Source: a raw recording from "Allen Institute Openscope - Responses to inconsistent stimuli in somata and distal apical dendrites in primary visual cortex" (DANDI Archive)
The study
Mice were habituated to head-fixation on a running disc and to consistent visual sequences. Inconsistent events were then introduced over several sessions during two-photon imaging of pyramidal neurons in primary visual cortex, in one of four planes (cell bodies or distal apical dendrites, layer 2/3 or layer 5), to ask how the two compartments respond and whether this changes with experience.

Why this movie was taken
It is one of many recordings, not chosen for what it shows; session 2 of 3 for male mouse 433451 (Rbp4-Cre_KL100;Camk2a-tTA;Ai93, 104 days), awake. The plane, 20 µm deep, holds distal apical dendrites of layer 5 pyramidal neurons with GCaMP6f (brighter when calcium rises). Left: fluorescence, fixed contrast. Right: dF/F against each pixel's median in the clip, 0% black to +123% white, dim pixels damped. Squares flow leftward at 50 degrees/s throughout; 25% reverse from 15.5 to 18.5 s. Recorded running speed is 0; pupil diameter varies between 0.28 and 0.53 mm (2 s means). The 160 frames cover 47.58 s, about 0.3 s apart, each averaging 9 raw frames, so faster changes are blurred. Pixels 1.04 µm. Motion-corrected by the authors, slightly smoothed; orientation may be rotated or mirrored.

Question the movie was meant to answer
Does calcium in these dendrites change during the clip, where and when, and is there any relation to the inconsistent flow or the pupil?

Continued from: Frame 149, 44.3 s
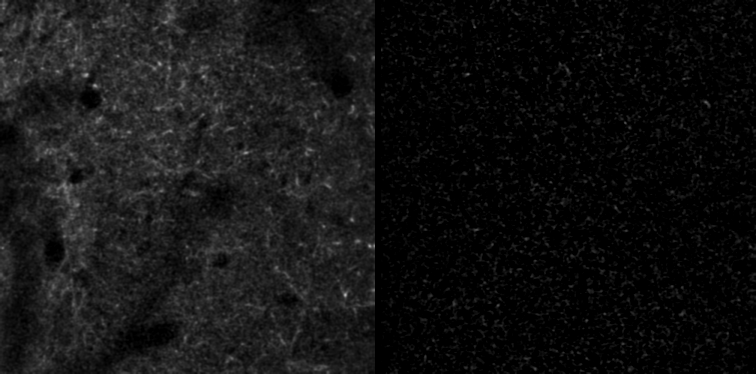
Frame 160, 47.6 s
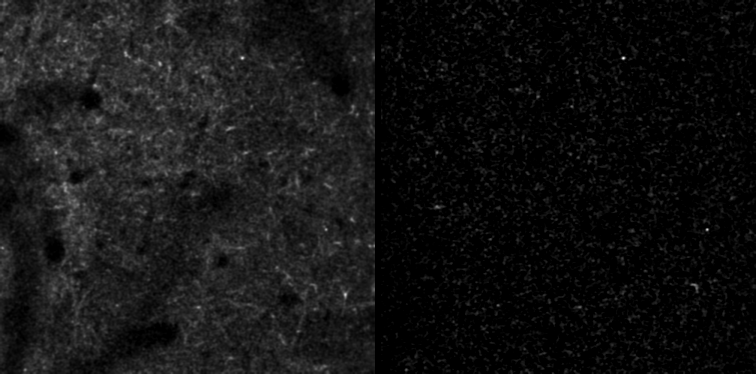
Layer 5 tufts end the clip mostly quiet, with two brief coincident events and then a few tiny signals. At 44.6 s three compact segments, spread over about 155 µm, brighten together; they are fading at 44.9 s and gone by 45.5 s. At 45.2 s three other pieces in a row about 75 µm long flash in a single frame. Each set could be one tuft crossing the plane at several points, or separate cells firing together.

A different pattern follows. A spot only a few micrometres wide appears at 46.1 s and another strengthens after it, and both are bright at 47.6 s, the first with dips between. The first had been active in the same place at 18.3-18.9 and 29.6-31.1 s, and the second had flickered in long bouts earlier. Signals that outlast one GCaMP6f transient and return to one point suggest spines, boutons or branch crossings with repeated calcium entry. A small hooked branch becomes active only at the end.

Across the clip, the strongest shared events fell outside the reversal, so one reversal cannot establish a response. Several of them came while the pupil was widening, which makes arousal the likelier, though unproven, partner.

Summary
The distal tufts of layer 5 pyramidal neurons lie in layer 1, where, from other work, feedback and neuromodulatory inputs meet spikes relayed from the soma. GCaMP6f reports the calcium that enters during dendritic spikes, plateaus or back-propagating action potentials; this movie cannot separate these sources. Most branches were silent most of the time. About ten segments already held calcium at 0.0 s, and brief events followed, many in branches that fired again later. One set fired at 15.6-15.9 s as the reversal began, another took over at 16.2 s, and near silence followed until it ended. Four segments flashed at 18.9 s, and different sets fired at 21.5, 22.1 and 22.4 s. The most widespread event began by 26.6 s, grew at 26.9 s, broke up through 27.5 s and partly rebounded at 28.1 s. A wide event at 32.6 s left one very bright branch until 33.2 s, and two further sets rose at 39.2 and 39.8 s. The clip ended quietly. Signals typically halved in one 0.3 s step. The resting mesh and vessels kept their pattern throughout, so drift in depth explains none of the main events.

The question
The movie answers this partly. Calcium clearly changes, in isolated branches throughout and in shared events at 22.1-22.4, 26.6-28.1, 32.6 and 38.9-40.1 s. A relation to the inconsistent flow is not established. The 15.6-16.2 s cluster began within one frame of the reversal, after a quiet frame, and was the strongest since the first second. But several of its branches fired together at 0.0 s without a reversal, about a fifth of other 1 s windows were as active, and there was only one reversal. In two flow clips from other mice, one burst began before the reversal and the other showed nothing unusual. The larger events came roughly 4, 8, 14 and 21 s after it ended, so direct responses to the switch are unlikely.

A relation to the pupil is suggested. In 2 s means, branch activity was higher when the pupil was growing (r = 0.58, better than any circular shift of the record), and another clip of this mouse gave 0.69. The pupil narrowed to 0.28 mm, then widened from 22 s to a peak of 0.53 mm at 38-40 s, spanning most of the large events. The resting mesh also followed pupil size here (r = 0.80), but not in the other clip (-0.18). These are few, slow cycles, the measure was chosen after looking, and tissue moved briefly in the other clip. In other work, rapid dilations accompany noradrenergic axon activity in cortex (PMC5105162).

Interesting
First, fixed sets of branches recur. Three segments fired together at 4.2, 6.9, 12.3 and 20.3 s; a set at one field edge at 15.0, 21.5, 38.0 and 41.9 s; a forked set at 22.1, 26.9, 29.6 and 31.1 s; and a wide set at 0.0, 15.6, 26.6 and 32.6 s. The arch, the hook and two spots fired at 0.0, 16.2 and 26.9 s, while the oblique and descending pieces rebounded without them at 28.1 s. In single layer 5 tufts of V1, only about 3% of transients were confined to one branch (PMC6974354), so the small sets are probably single tufts and the wide one several cells. I am confident of the recurrence, less of the assignment. Sparse-label tracing would test it.

Second, the 39-40 s event used branches absent from all these sets, and its parts followed one another: a distant segment, the close group, then branches 200-300 µm away. Recruitment could pass between cells, or independent events could coincide. Unaveraged frames and shuffled event times would help.

Third, a spot a few micrometres wide was active at 18.3, 29.6-31.1 and 46.1-47.6 s without the mesh around it. It may be a spine, bouton or branch crossing with repeated calcium entry. Higher magnification and a calcium-independent label would decide.

